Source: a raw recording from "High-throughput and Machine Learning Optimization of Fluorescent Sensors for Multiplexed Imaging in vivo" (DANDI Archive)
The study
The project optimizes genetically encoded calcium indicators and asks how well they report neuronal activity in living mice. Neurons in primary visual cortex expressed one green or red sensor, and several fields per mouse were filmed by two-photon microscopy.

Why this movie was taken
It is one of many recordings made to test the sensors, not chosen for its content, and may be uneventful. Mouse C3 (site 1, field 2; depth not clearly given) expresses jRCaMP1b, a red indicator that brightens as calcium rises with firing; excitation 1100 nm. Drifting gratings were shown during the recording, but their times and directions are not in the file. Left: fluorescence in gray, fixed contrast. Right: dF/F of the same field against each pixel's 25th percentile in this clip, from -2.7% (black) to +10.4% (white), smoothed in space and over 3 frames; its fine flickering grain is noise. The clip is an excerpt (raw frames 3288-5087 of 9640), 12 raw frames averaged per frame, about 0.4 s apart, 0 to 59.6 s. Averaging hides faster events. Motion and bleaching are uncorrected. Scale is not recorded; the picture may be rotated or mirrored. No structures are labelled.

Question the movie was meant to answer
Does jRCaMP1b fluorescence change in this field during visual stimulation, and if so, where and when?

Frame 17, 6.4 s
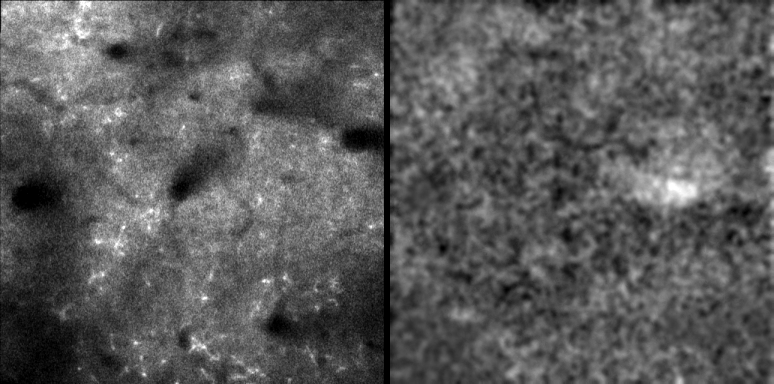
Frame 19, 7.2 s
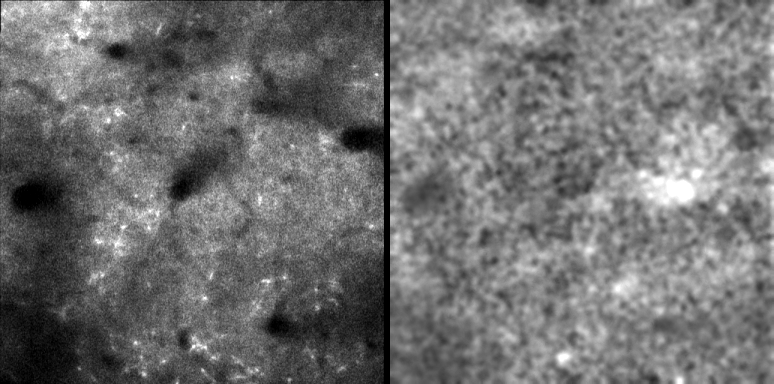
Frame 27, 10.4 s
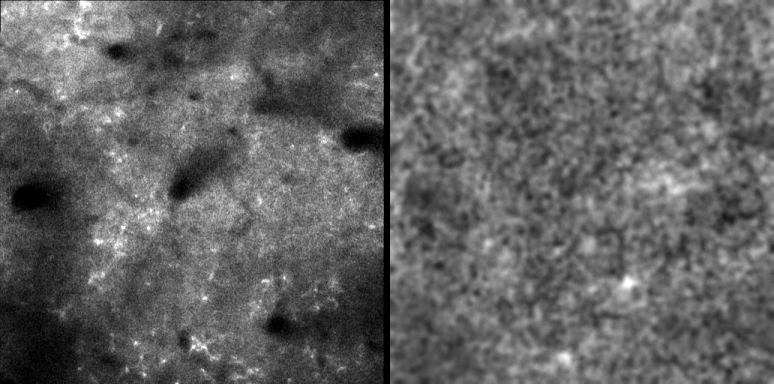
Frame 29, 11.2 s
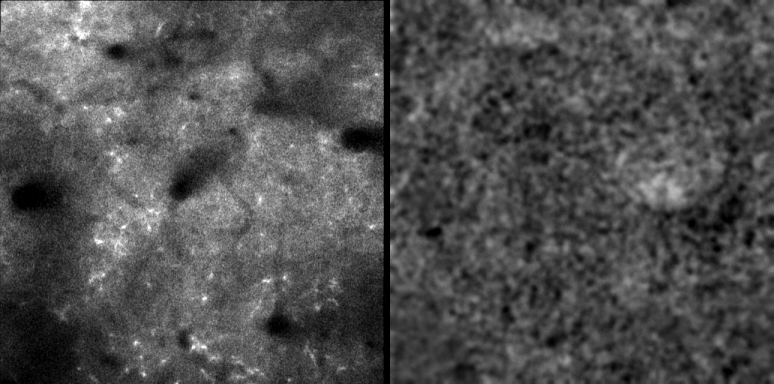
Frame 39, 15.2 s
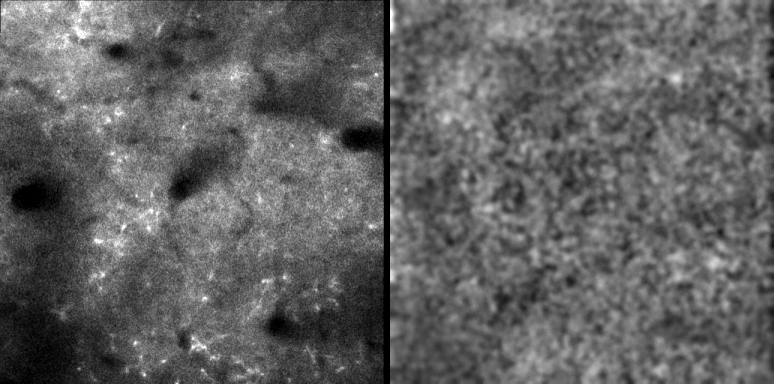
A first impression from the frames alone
In both large episodes the active neuropil shifts toward the central vessel over one to a few seconds. In the first episode the core stays nearly fixed from 4.8 to 7.2 s, but the activity left at 8.4 s is centred closer to the central vessel. In the second, the focus at 28.8 s becomes a broader patch at 30.4 s and a band nearer the central vessel at 32.0 s, when a small cluster also appears across that vessel. The shift is roughly a cell body's width or more and goes the same way both times. Ordinary cortical travelling waves cross such distances in milliseconds, so this would be slow sequential recruitment of neighbours, or sites with different decay times. One speculative alternative is a local calcium micro-wave, an artefact I recall being reported in hippocampus after viral expression of calcium indicators; its occurrence in visual cortex would need checking. For a sensor test that would matter.

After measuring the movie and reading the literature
Faint cortical glow shifts sideways, twice
In both of the two large episodes seen in one minute, a faint patch of calcium signal in a mouse's visual cortex brightened at nearly the same spot and its centre then moved the same way over about three seconds, but whether it truly travelled or passed between fixed spots is undecided.

In both large episodes of this one-minute excerpt, a faint patch of neuropil signal brightened at nearly the same spot, and its centre then moved left toward the central vessel. That part of the first reader's account is confirmed, 2 of 2. The speed was -12.8 and -15.0 px/s with one tracker, whereas stationary artificial patches gave -0.2 +/- 1.9. All 48 analysis settings kept the direction, although the speed ranged from -5.8 to -20.8 px/s. A weaker third hump did not pass.

Whether anything travels is a different question, and here the evidence splits. Two fixed sites describe episode 1 better than a moving patch; a moving patch describes episode 2 better, though the competing two-site fit may have failed there. Sites do start in order from right to left in both episodes, so unequal fading alone is an unlikely cause. But finer onset ordering is not significant in episode 2. The left zone gained about 3% in each, beyond all 78 control tiles; the core had not fallen in episode 1 over the same windows.

Tissue motion and focus are poor explanations. Blood vessels are less well excluded: a crude width measure of the central vessel falls slightly and correlates with the core at -0.48. Averaging twelve raw frames may smooth separate events into an apparent glide, but cannot invent a delay of several frames.

The most economical account is ordered local activation whose mechanism is unknown. The core begins before a field-wide, grating-locked rise, and both shifts fall near such a rise. Left sites might therefore simply answer that grating: V1 neuropil can carry direction information. They responded little in five other trials, but directions are not recorded. The decisive test, the full raw recording with stimulus times, could not be run.

The nearest published phenomenon is the hippocampal microwave after viral indicator expression, at 5-25 um/s. Somata look about 10-12 px wide, so the present shift might be about 5-25 um/s, but the scale is not recorded and this agreement is weak. That study found none in cortex in more than 20 mice. No comparable patch appeared in 0 of 5 other movies; the apparent movers with jRGECO1a are mainly separate cells lighting in turn. The record does not mention it, and no paper of the dataset was found.

What is left is modest: a reproducible sideways shift in one field of one mouse, seen twice, with a travelling microwave possible but not favoured.

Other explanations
1. Fixed sites in sequence, with grating-driven left sites: about 0.45, including a purely spontaneous version. For: above. Against grating drive alone: the left zone's ON-minus-pre change is +2.6 and +2.3 in these two trials and -1.3 to +0.3 in the other five; middle half-rise precedes the grating rise in episode 2. The needed test, trial directions and more repeats, cannot be run: stimulus times and directions are absent and only 1,800 of 9,640 raw frames are available.
2. Sites with the same onset but different decay: about 0.05. Against: later rise on the left in 2 of 2.
3. Hemodynamics: about 0.08. A dark vessel-like spot at (288,177) lies by the core. A width proxy for the central vessel falls by about 2-3% near the episodes (rest SD 0.9%, correlation with core -0.48); the small spot's proxy correlates +0.42. These count against my neuronal reading; the proxy is crude, because nearby brightening itself alters it.
4. Motion or focus: about 0.03; against: a check, where the same test detects a shift in rec_16245580.
5. Astrocyte calcium: about 0.04; untested.
6. Seizure front: unlikely; V1 seizures spread at about 0.48 mm/s and exceed visual responses.
PROCESSING: averaging 12 raw frames can blur motion and hide fast steps, and could make fixed events look gradual, but 0.4 s bins cannot produce an ordered delay of several frames. The right panel's 3-frame running mean was not used; removing my own temporal filter left the direction unchanged. The static baseline cannot shift a centroid over time. The clip is an excerpt, so frequency and consistency over the recording are unknown.

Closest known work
Nearest: PMC11265795 (opened, passages read): Ca2+ microwaves in hippocampus after AAV-synapsin GCaMPs or R-CaMP1.07. Same: confined, slow (5-25 um/s), plateau-like, a red RCaMP also showed them. Different: CA1/CA3, 200-300 um across; none seen in V1 or somatosensory cortex in more than 20 mice with GCaMP6s; here a much smaller patch, a few percent dF/F, near grating onset. Left as new: a small ordered neuropil shift in V1 with jRCaMP1b, two episodes, cause unknown.
PMC5550430 (opened, passages read): V1 seizures start as standing waves, then spread at about 0.48 mm/s; far faster and larger, drug-induced.
PMC5519560 (opened, passages read): V1 neuropil patches respond reliably to gratings and carry direction information; supports fixed grating-driven sites.
PMC4846379 (opened, passages read): jRCaMP1b in V1, half-decay 500 ms after stimulus end; no such shift in the passages read.

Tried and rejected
The claim of my earlier draft that the core falls as the left rises holds in only 1 of 2 episodes over the measured windows, and is withdrawn. Rank order of binned onsets failed in episode 2 (rho -0.44). The third hump gave no slope beyond the null. The same slope statistic at the other five grating onsets gave +24.2, +1.9, +0.5, -5.5 and -5.6 px/s, against -11.4 and -11.0 in the two episodes: those windows hold no clear patch, so the values are mostly noise and are not a null for it. A first injection null crashed and was redone. Light leak was considered for the 8 s rhythm: on-minus-off grows with brightness, so it is mostly not additive. Vessel diameter was tested only by a crude proxy.

